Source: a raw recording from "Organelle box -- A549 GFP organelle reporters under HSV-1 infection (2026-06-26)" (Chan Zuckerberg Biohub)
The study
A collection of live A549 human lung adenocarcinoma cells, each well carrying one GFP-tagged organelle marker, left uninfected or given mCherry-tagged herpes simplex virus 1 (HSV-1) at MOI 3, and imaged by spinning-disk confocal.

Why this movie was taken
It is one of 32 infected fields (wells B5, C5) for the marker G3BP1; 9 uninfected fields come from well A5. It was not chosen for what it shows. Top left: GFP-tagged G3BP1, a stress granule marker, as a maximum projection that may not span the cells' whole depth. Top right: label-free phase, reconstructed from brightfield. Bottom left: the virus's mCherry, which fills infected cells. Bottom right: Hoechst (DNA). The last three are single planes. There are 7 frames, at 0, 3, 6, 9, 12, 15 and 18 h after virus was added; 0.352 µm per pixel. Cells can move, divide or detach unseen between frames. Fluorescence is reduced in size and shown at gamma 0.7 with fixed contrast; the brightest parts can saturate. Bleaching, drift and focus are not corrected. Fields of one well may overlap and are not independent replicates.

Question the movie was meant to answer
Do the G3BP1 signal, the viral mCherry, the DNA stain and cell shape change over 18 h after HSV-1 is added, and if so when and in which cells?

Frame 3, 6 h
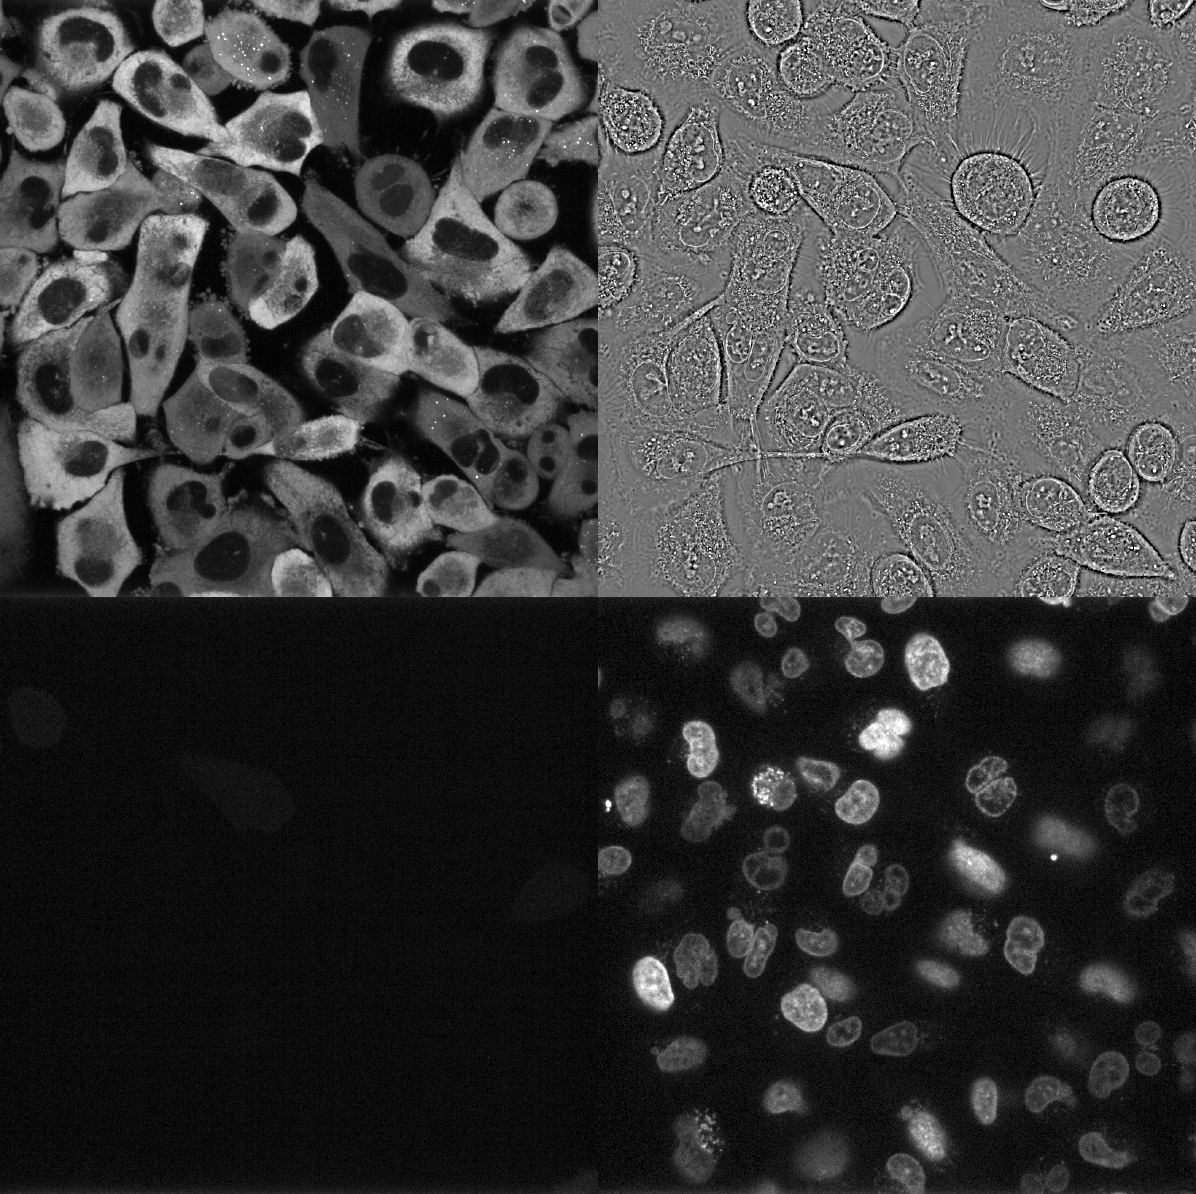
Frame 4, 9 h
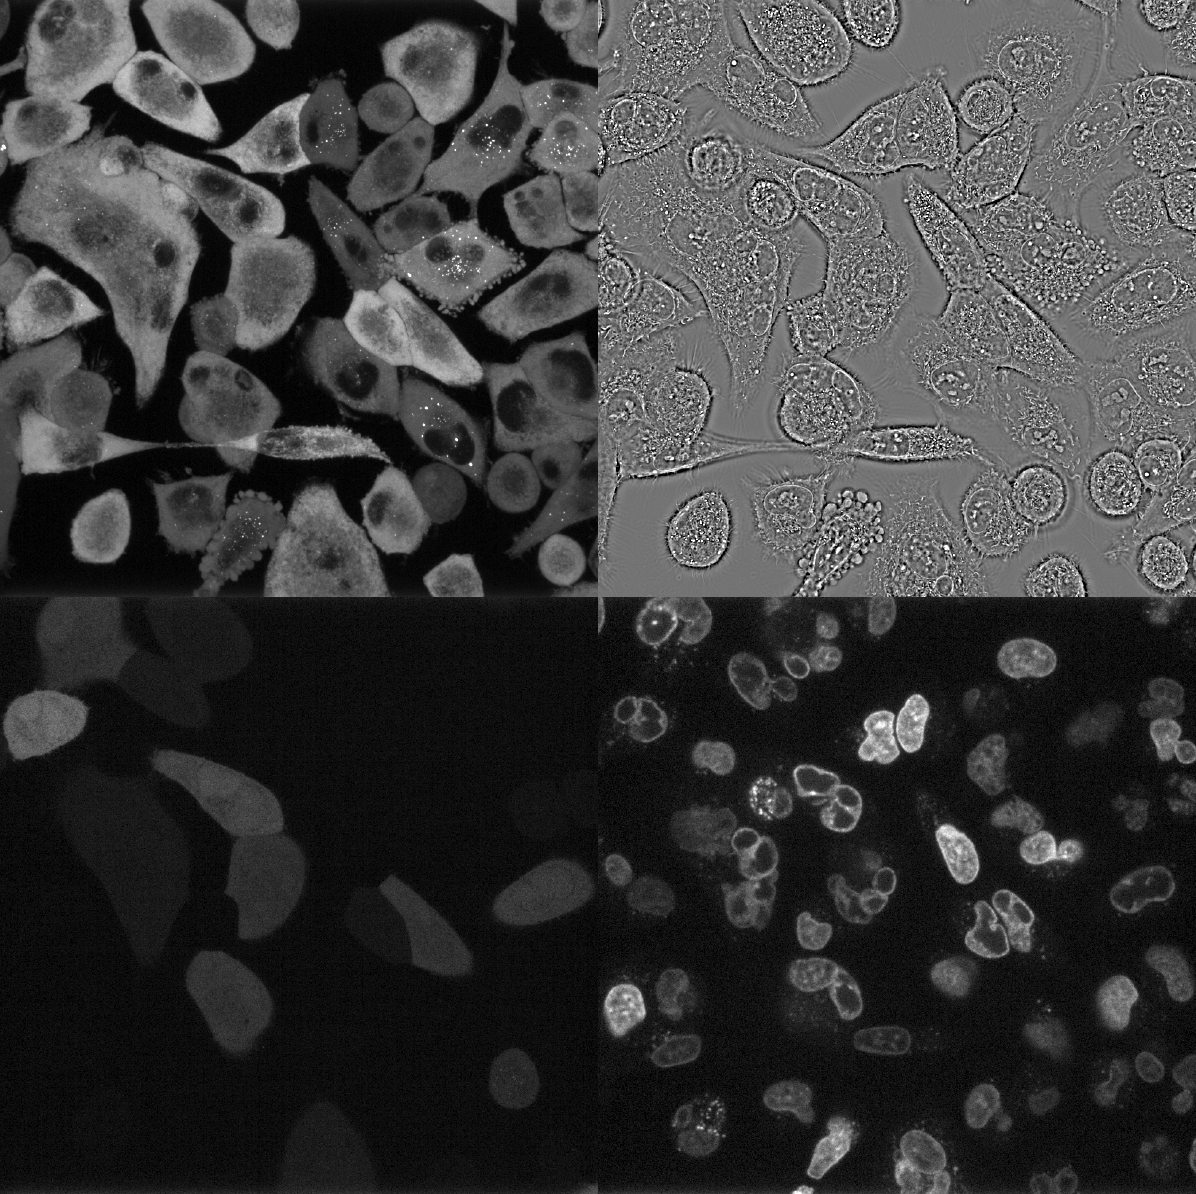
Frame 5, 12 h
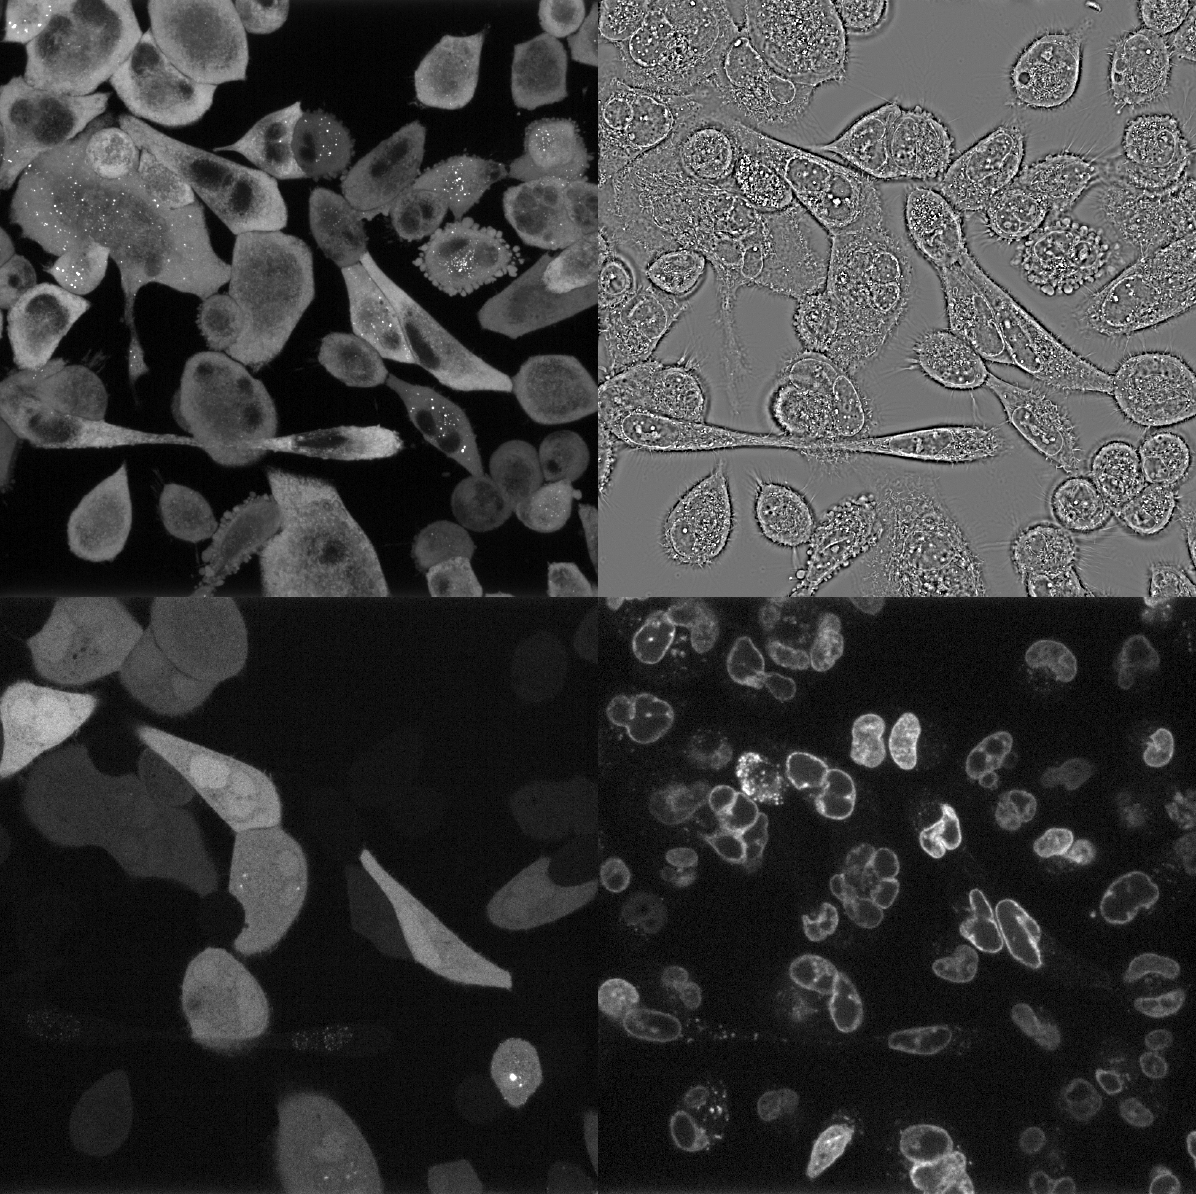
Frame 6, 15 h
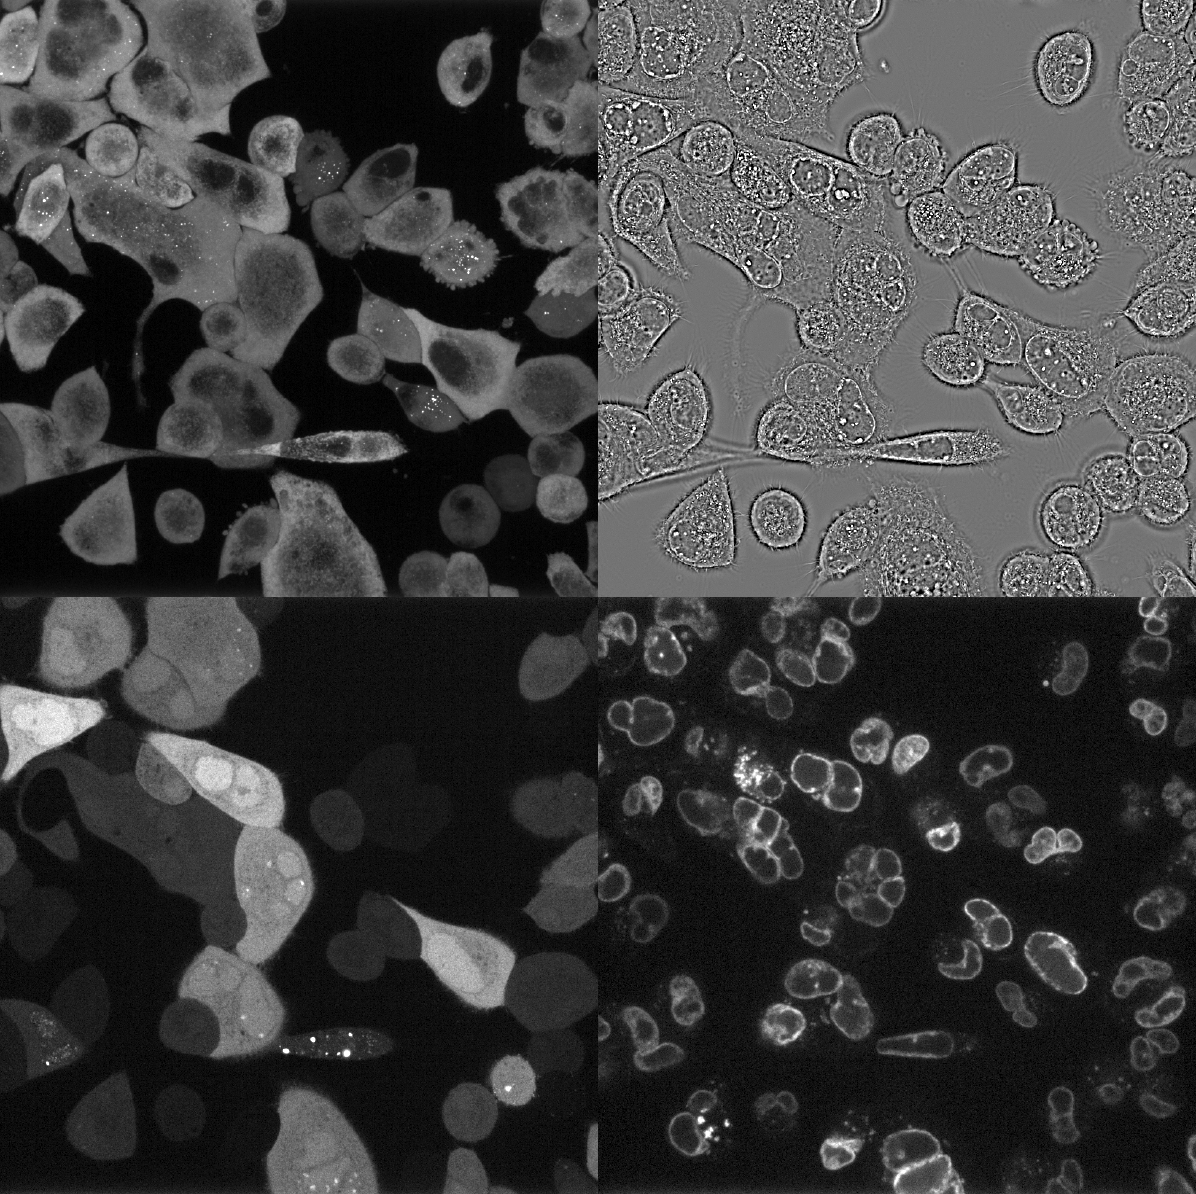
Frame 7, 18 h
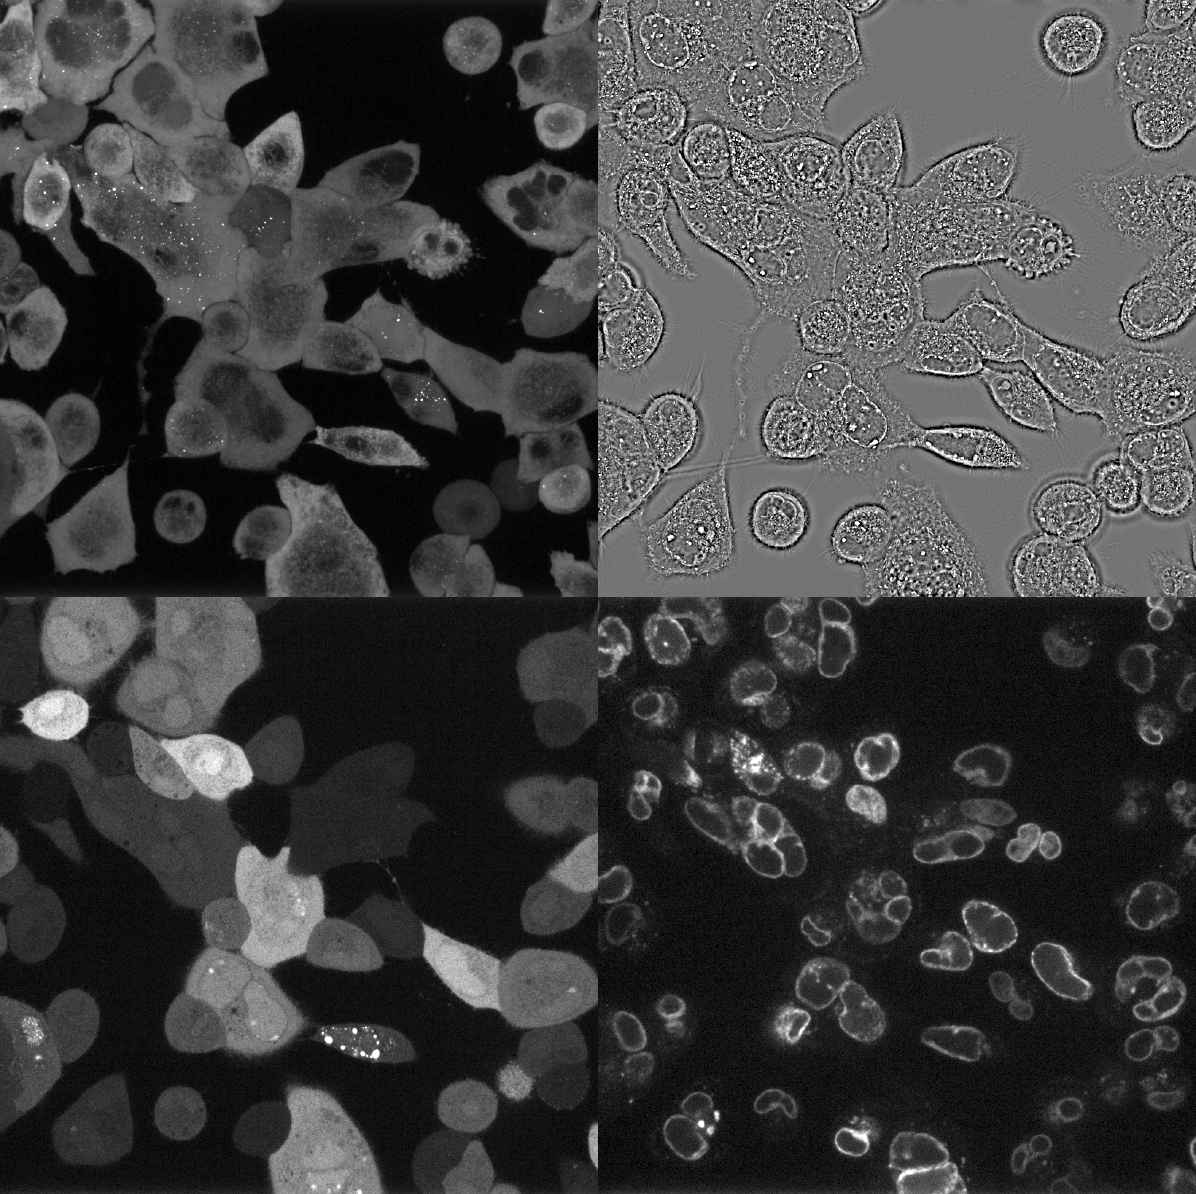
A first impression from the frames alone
A blebbing cell with puncta survives for hours, never shows mCherry, yet its DNA becomes rimmed. The frames show blebs and G3BP1 puncta by 9 h, persisting to 15 h, with fewer puncta and a smaller rounded body at 18 h. mCherry stays undetectable, but sharp DNA rims appear by 15 h. Apoptotic blebbing often ends sooner, so this may be an infected cell held in translational arrest, or one dying slowly. Rims fit either viral replication compartments or condensing chromatin. Identity across 3 h gaps is probable, not certain.

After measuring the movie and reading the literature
Blebbing cell stays intact without viral red signal
In a culture given herpes virus, one lung cell bubbled at its edge from 9 to 18 hours and formed protein granules but never showed the viral red protein or a clearly hollowed nucleus; of nine such bubbling cells picked out by eye and followed, four later turned red and five did not.

HSV-1 turns most of these A549 cells red and pushes their DNA to the nuclear edge. The first reader chose a cell that blebs, carries G3BP1 puncta, never turns red, and yet gains a DNA rim.

No caspase, viral-gene or translation readout exists here, so infection of this cell, its mode of death and translational arrest are all untested. What is seen: it blebs in 4 of 4 frames from 9 to 18 h in GFP and phase, shows 11, 13 and 18 strict puncta at 9, 12 and 15 h, and far weaker ones at 18 h. Its mCherry stays at background within about 1 SD, while the same measurement catches a neighbour turning on.

The rim claim is overstated. A thin edge is present at 9 h, when the nucleus first comes into focus. Rim/core reaches 1.28 at 15 h, above most sharp uninfected nuclei (95th percentile 1.05, maximum 1.36), then falls to 1.12; red cells have medians of 1.79 and 1.92. The interior stays full of DNA. Focus and rounding could explain much of it.

Of nine blebbing cells picked by eye and followed in four infected movies, four became smooth and red by 18 h and five stayed negative. Among the seven with puncta, two turned red. Blebbing is thus survivable in some cells, but delay is not the usual outcome seen. Two uninfected movies showed no cell with blebs and puncta together, though one ragged, bleb-like cell appeared without puncta, so blebbing alone is not shown to be viral.

Strict puncta mark 29 of 172 nuclei at 9 h in infected fields against 1 of 58 uninfected. At 12 h they mark 18 of 63 non-red nuclei and 3 of 123 red ones. Against a strict block, 10 of 16 punctate nuclei at 18 h are red, and the chosen cell's puncta faded without red following. Only one uninfected well exists, and nuclei are not independent.

I favour a virus-exposed cell in so-far non-lethal blebbing with delayed or blocked expression, at about 50%. Slow apoptosis and an uninfected bystander are each about 20%: only 14 of 162 nuclei are non-red at 18 h, near the 5% expected uninfected at MOI 3. The puncta could be stress granules or RNase L bodies (PMC7008361). GFP is a maximum projection and can stack puncta; mCherry and DNA are single planes.

No paper comes with the record. The nearest opened is PMC6570482, on abortive and late HSV-1 infection in single cells; PMC6832731 explains the rims of red cells. What is left as new is a small descriptive link between blebbing, G3BP1 puncta and late or absent reporter.

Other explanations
(a) Slow apoptosis or dying after abortive infection, about 20%. For: blebs and shrinkage persist to 18 h; A never recovers on film. Against: steady nuclear area, no fragments, retained GFP. No caspase test.
(b) Cell not productively entered, about 20%. For: only 14 of 162 nuclei (9%) are mCherry-negative at 18 h, not far above the roughly 5% Poisson predicts uninfected at MOI 3; A's filled nucleus resembles them. Against: strict puncta are rare in uninfected wells. Reaction to infected neighbours is not excluded.
(c) Viral replication compartments without mCherry, about 5%. For: rim/core 1.28 at 15 h exceeds the control 95th percentile (1.05), ray ratio 1.6-1.7 at 12-15 h. Against: both fall at 18 h, and the interior never clears. C_5_1 (405,410) at 18 h looks partly cleared and red-negative, by eye only.
(d) Rim mainly optical: after 6 h the nucleus entered the focal plane and the cell rounded. Compatible with the above; likely accounts for much of the modest rim.
(e) Puncta are RNase L-dependent bodies rather than stress granules: G3BP1 marks both (PMC7008361); undecided.
(f) mCherry missed by focus: unlikely, since the nucleus is in the Hoechst plane and neighbours are detected; the mCherry plane itself is not independently verified.

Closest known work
Nearest opened: PMC6570482 (Drayman 2019), live imaging and scRNA-seq of HSV-1 in fibroblasts. Same: abortive infection and wide spread of onset. Left as new: linking late or absent reporter to blebbing and G3BP1 puncta in single A549 cells, as a small descriptive series only.
PMC4810271 (opened): granules do not accumulate with HSV-1 strains F and KOS, but form late with vhs-defective HSV-1. Differs: a minority of cells here form puncta; the strain's vhs status is not given.
PMC12011305 (opened): PKR/eIF2alpha arrest limits HSV-1 after ADAR1 loss, including A549; bulk assays, depleted cells.
PMC7008361 (opened): small G3BP1 RNase L bodies in A549 after dsRNA; no HSV-1.
PMC6249643 (opened): HSV-1 cytopathic effect from 8-10 h in HeLa; blebbing scored for vaccinia; abstract says all three viruses induced apoptotic features.
PMC6832731 (opened): HSV-1 chromatin marginalisation with replication-compartment growth; explains the rims of red cells.
PMC3185536: search abstract only, HSV delays apoptosis. PMC6052315: not available.

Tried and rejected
- Loose puncta detectors failed the negative control (34/45 uninfected nuclei at 0 h) and were replaced. The strict one gives 0-3 control nuclei per time point, but its threshold was chosen after seeing controls. The intermediate setting (2.2x) agrees: 36/172 vs 5/58 at 9 h.
- First mCherry background was biased; replaced by the GFP-empty median.
- Automatic rim ratio for B at 18 h (0.47) was a segmentation failure; ray profiles used.
- 'Rimmed means infected' was dropped: focus changes the index and sharp controls reach 1.36.
- Not done: automatic or blinded bleb scoring, exhaustive follow-up, per-movie puncta breakdown, brightness matching between red and non-red cells. Puncta within 35 px of a nucleus may belong to a neighbour.
- p values (12 h 3e-7, 15 h 3e-5, 18 h 7e-4) treat nuclei as independent, which they are not: two infected wells, one uninfected well.
- Display and projection: GFP is a maximum projection, so overlapping cells can add puncta and rounding can concentrate them. Blebs are confirmed in single-plane phase. mCherry and Hoechst are single planes, and the plane can create or sharpen a rim. 3 h sampling hides events between frames.

